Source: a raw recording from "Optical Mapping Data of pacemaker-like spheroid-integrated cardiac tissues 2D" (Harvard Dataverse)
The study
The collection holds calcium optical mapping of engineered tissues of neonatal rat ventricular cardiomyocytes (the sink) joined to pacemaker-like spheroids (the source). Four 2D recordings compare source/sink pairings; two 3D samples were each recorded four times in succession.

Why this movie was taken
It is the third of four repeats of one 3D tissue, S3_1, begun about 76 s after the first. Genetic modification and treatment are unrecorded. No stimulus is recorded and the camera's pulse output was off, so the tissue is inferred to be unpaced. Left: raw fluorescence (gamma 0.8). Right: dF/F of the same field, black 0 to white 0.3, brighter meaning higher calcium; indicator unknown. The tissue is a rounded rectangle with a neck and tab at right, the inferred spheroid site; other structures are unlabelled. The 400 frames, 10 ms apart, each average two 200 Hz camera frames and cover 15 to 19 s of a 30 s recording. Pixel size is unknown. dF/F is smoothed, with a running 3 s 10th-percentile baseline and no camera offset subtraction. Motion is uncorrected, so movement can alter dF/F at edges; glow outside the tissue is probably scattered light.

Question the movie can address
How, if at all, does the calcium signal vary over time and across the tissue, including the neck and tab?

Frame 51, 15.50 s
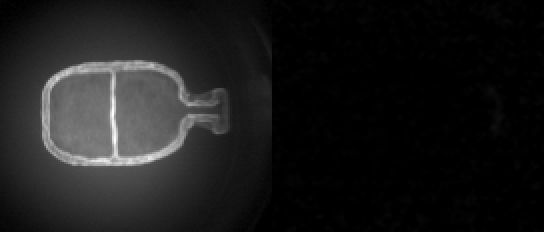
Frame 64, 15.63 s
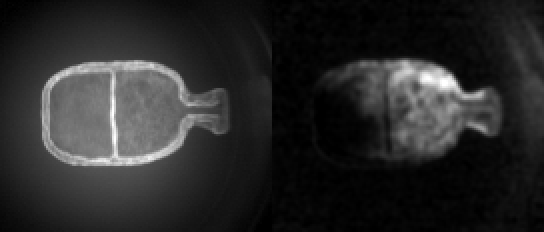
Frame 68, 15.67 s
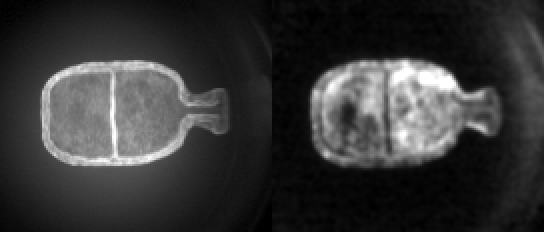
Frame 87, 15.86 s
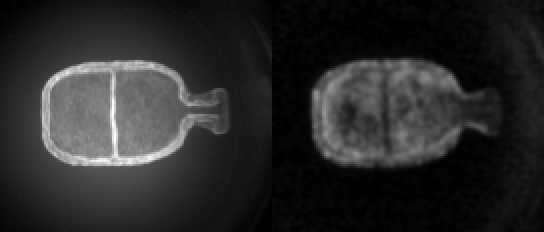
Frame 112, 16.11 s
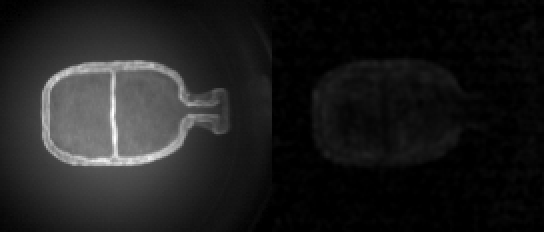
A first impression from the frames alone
The first active site wanders within the tab, and the beat starting farthest from the exit takes longest to capture the body. Seen: the first faint rise is an outer-rim arc in beat 1 (about 15.47 s), near the trailing corner in beat 2 (about 16.42 s), and in the leading half in beats 3 and 4 (about 17.43 and 18.40 s). Beat 2, which starts away from the leading exit, leads the shoulder by about 160 ms; the others lead by roughly 100-110 ms. First-rise intervals are therefore about 0.95, 1.01 and 0.97 s, whereas wavefront intervals are 1.00, 0.95 and 0.96 s. The long and short intervals change places because beat 2 is held up inside the source. Inference: part of the beat-to-beat variation in the body may come from variable travel or recruitment time within the tab, as well as from the clock itself. Competing pacemaker cells with a shifting leader, as known in the sinoatrial node, would produce this. Four beats and dim onsets make the link only suggestive.

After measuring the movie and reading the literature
A corner of the pacemaker fires early, sometimes
In one lab-grown heart tissue, a small corner of the presumed pacemaker bud lit up early in 11 of 15 beats and stayed quiet in 4, yet all 15 beats left by the opposite corner.

Tests that would show the trailing corner starting the beat and delaying capture came out against it or cannot be run. In the 11 beats where it is active early, the delay to the leading corner ranges from 15 to 100 ms, and its link to interval length loses significance once leading-corner timing is held fixed (p 0.19). Silencing the corner, voltage, the full 30 s recordings and a second tissue are unavailable.

What stands is the observation. Every beat of this tissue begins as a faint calcium rise in the tab, the presumed spheroid, roughly 100-190 ms before the body fires. In the main movie the earliest site was mid rim, trailing corner, then leading half twice, with leads of 128, 189, 112 and 119 ms, and long and short intervals change places as described. The patterns are in raw fluorescence, repeat between odd and even frames of a beat (r 0.42) and not between beats (-0.03). Three further recordings of the same tissue agree: first-site distance from the exit predicts lead without the discovery movie (rho 0.66-0.70, n=11). Much of this is selection, since any site that starts early gives a long lead: shuffling yields rho 0.53 against 0.83 observed (p 0.013).

The shifts come largely from one place. The trailing corner is active early in 11 of 15 beats and quiet in 4. The two groups are distinct in dF/F, but in raw signal only in the earlier windows, so all-or-none firing is not established. The firmer result is what follows: the 4 quiet beats have the four highest later peaks at that corner, in six of six raw settings and within three of three recordings, with no such effect at three other rim positions. Foot gain and peak loss fall on the same pixel. The simple reading, an inference, is a patch that sometimes fires early and is partly spent when the main wave sweeps back. That wave left through the leading corner in 15 of 15 beats.

That a beat is held up in the source is only partly supported. Lead does correlate with the interval ending on that beat (permutation p 0.03), but a longer pause may simply give early cells more time, as the leading corner also starts earlier then. Quiet-corner intervals lie within the range of the rest.

Patchy early calcium and competing leaders are known in the native node and shifting sites in rat monolayers. The nearest engineered system, PMC6864514, scores origin as source or sink in the passages read. The record reports no analysis. New here is origin within an engineered source, beat by beat, in one tissue: a new case of a known kind.

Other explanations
1. Slow conduction from the true first site ("held up in the source"), about 25%. For: distance-lead rho above the selection null (p 0.013); the four clearest trailing-corner beats have leads of 183-194 ms; lead tracks interval. Against: trailing-to-leading delay 15-100 ms; 183 ms lead with a 955 ms interval beside 114 ms with 951 ms; first-rise intervals only modestly steadier (SD 58 vs 74 ms); trailing-onset timing from the previous exit is no steadier than the beat itself (SD 73 vs 74 ms).
2. Longer diastole gives early cells more time, or residual decay hides the foot after short intervals; about 50% as part of the lead-interval link. For: leading-corner onset is also earlier with longer intervals (rho -0.94 by kymograph; 0.65 for lead by ROI); neither corner survives adjustment for the other. Against as a full account: trailing corner present at 866, 925 and 955 ms, absent at 951 and 960 ms.
3. Graded subthreshold calcium release or electrotonic foot, about 30%. For: the gap between groups is not significant in raw signal near exit; one quiet beat is intermediate. Against: lower later peak at the same pixel; clear gap at earlier windows. No voltage recorded.
4. Noise, threshold or running-baseline artefact, under 3%. Against: raw half-frame repeatability, opposite peak change in raw signal.
5. Movement, under 3%. Against: no pre-exit displacement (main movie only).

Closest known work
NEAREST: PMC6864514 (opened in passages). Same: pacemaker spheroids joined to neonatal rat ventricular cells, calcium mapping, origin of beats scored. Differs: 2D sinks; in the passages read, origin is scored only as source or sink. Left as new: beat-by-beat origin inside the source region, with an intermittently early patch and a fixed exit.
PMC4452796 (opened): rat monolayers whose initiation site changes among up to 3 sites in 30 s. Same shifting site; differs in having no designed source or exit.
PMC7770336 (opened): two competing leading regions in rat and human atrium, beat by beat. Differs: native tissue, drug-driven shifts.
PMC9780451 (opened) and PMC13174630 (opened): patchy local calcium before or between the common impulses in the native node, with some cells not firing. Closest mechanism; differs in cell scale and native node.
PMC9583221 (opened): two-part pacemaker-atrial tissue, initiation site by end only.
PMC9665107 (not in the collection): known only as cited in a check.

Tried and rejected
CAME OUT AGAINST
- Two-state foot in raw signal: not significant in 2 of 4 windows at the spot, nor in any of 4 with the larger box.
- Constant trailing-to-leading delay: 15-100 ms.
- Trailing lead vs interval with leading-corner lead held fixed: p 0.19; converse p 0.16.
- Trailing vs leading lead: rho 0.39, p 0.15 (15 beats); 0.51, p 0.11 (11 beats).
- Fixed delay from previous exit to next first rise: 758-938 ms, SD 55.
- Quiet corner and shorter interval: p 0.32.
- Foot vs trailing/leading peak ratio, and vs upstroke time: no relation.

LIMITS
- The foot map in a check is circular, since beats were grouped by foot; the peak map is the independent test. The grouping was found by looking, so p values are exploratory.
- ROI thresholds at 0.4% were unstable.

CANNOT BE RUN: unaveraged 200 Hz data, the other 26 s of each recording, a second tissue, voltage, silencing of the corner.

PROCESSING: averaging two camera frames blurs onsets by at most about 10 ms, too little to make 60-70 ms lead changes. Running baseline and clipping at 0 could sharpen the two dF/F groups, as the weaker raw gap shows, but cannot make the raw odd/even agreement or raw peak change. Two-dimensional projection cannot separate overlapping layers, so "first site" is first visible site. The 4 s excerpt limits beats to 3-4 per recording.

